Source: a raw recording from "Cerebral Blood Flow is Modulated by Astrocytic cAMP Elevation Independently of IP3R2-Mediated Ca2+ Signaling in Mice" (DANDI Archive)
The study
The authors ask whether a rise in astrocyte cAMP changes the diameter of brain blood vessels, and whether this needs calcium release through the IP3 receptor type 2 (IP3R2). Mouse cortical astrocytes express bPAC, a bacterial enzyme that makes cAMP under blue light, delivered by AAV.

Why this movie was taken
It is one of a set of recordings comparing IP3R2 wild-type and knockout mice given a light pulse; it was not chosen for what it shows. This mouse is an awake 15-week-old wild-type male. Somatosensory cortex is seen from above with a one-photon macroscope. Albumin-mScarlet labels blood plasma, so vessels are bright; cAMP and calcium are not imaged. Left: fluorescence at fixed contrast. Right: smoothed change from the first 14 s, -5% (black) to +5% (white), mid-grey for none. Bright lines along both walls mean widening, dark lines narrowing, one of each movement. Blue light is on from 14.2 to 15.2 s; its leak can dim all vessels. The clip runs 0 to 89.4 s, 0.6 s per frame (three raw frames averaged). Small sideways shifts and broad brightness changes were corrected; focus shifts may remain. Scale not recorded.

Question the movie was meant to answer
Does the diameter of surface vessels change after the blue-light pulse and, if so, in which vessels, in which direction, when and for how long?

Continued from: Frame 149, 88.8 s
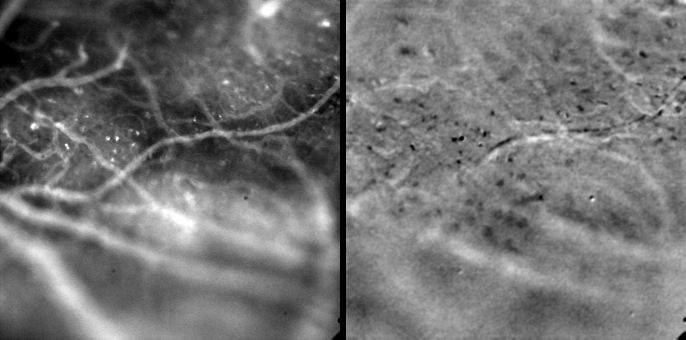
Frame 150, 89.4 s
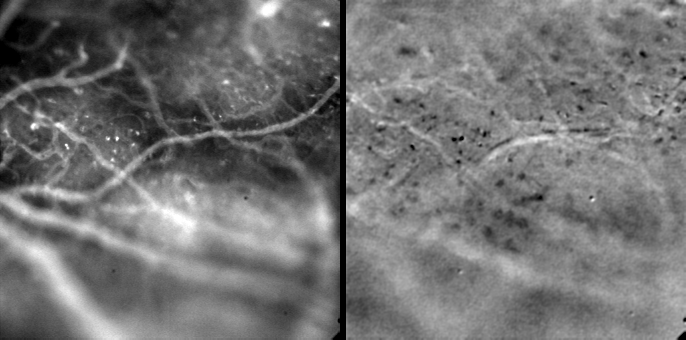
The arterial network ends the clip near its pre-light diameter, with no new dilation under way 74 s after the pulse. The probable arteriole still has a brighter lower edge around the bend and a dark upper edge through its middle, so it remains mostly displaced. Its distal wall lines fade, and the trunk's last patches weaken, which fits tone having returned, although the trunk's blurred walls hide its width.

The venule instead starts a new cycle. Its fine branches and upstream segment, almost clear at 88.8 s, brighten toward the arteriole crossing, while the downstream stretch and the curved vessel beyond the arteriole fade. Plasma-rich blood is probably entering just as the last portion leaves, and the arteriole shows no matching swing, again separating blood content from arterial tone.

The light therefore produces no clear, lasting diameter change here. The later dilations look larger than those before the pulse, but only about 14 s of baseline exists, so cAMP-enhanced vasomotion and spontaneous or arousal-linked variation cannot be told apart.

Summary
Smooth muscle probably sets the diameter of this cortex's surface arteries by relaxing and contracting, while veins carry blood of varying plasma content. The long vessel, probably an arteriole, cycled before any light by about 6% either way: narrow at 0.0 s, wide at 2.4-4.8 s, narrow at 6.6-7.2 s, wide at 9.0 s and narrow at 14.4 s. It was wide again by about 5% at 15.6-17.4 s, just after the pulse, narrow at 20.4 s and wide at 22.2 s, all within the pre-light range.

Larger dilations, shared with the trunk and corner vessels, came at 39.6 s (12%), 46.8 s (13%), 60.6 s (19%), 69.0 s (8%) and 85.2 s (21%). Their strong phases lasted about 1-4 s. Swings at 50.4, 73.2, 76.2 and 82.2 s were no larger than those before the light. Narrow phases followed several, as at 42.6, 63.0 and 70.8 s. The four largest began with a sudden small tissue shift, which suggests that the mouse moved. By 89.4 s the arteriole was near baseline diameter, slightly displaced. Meanwhile the fine-branched venule alternately brightened and dimmed along its length, probably as plasma-rich and red-cell-rich blood passed through. Astrocyte cAMP and calcium were not imaged.

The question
The movie answers partly. Diameter changes clearly after the pulse, but the light cannot be shown to cause it. The probable arteriole widens, with its proximal segment and the trunk widening less (about 6-9% at 60.6 s, the trunk's edges being blurred); the broad probable vein changes by about 1%. The larger swings start about 23 s after the pulse and recur until about 87 s. Full narrowing at 42.6, 63.0 and 70.8 s argues against a held dilation. Movement or arousal is a strong alternative, because in awake mice brief body movements dilate arteries through neural activity (PMC8802326). Another recording of this mouse widened by about 17% at 15.6 s, a knockout by about 16% at 18.0 s and another wild type by about 10% at 16.2 s, so the response right after the light varies, even within one mouse, and can occur without IP3R2. With 14 s of baseline, few recordings and no unlit control, IP3R2 dependence stays unsettled.

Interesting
1. Arterial swings are larger after about 38 s, and the biggest begin with tissue shifts. Movement or arousal probably drives them, though astrocyte cAMP might strengthen vasomotion without raising mean diameter, and swelling arteries could themselves push tissue. Confidence is high for the larger swings, moderate for the link with movement and low for any cAMP role. Test with long baselines, bPAC-negative light controls, and pupil and movement tracking.

2. The venule's brightness travels from fine branches downstream and is not locked to arterial swings. Capillary beds may deliver alternating plasma-rich and red-cell-rich blood, often every 3-4 s. Confidence is moderate; focus and width changes could contribute. Test with labelled red cells and fast line scans in the venule and its feeding branches.

3. The distant arteries dilate and recover nearly together, sometimes within a second. This could reflect shared neural drive, conduction along endothelium, or pressure pulses stretching the walls. Confidence is moderate for synchrony and low for mechanism. Test with faster imaging alongside blood pressure and behaviour, and by blocking adrenergic input or gap junctions.

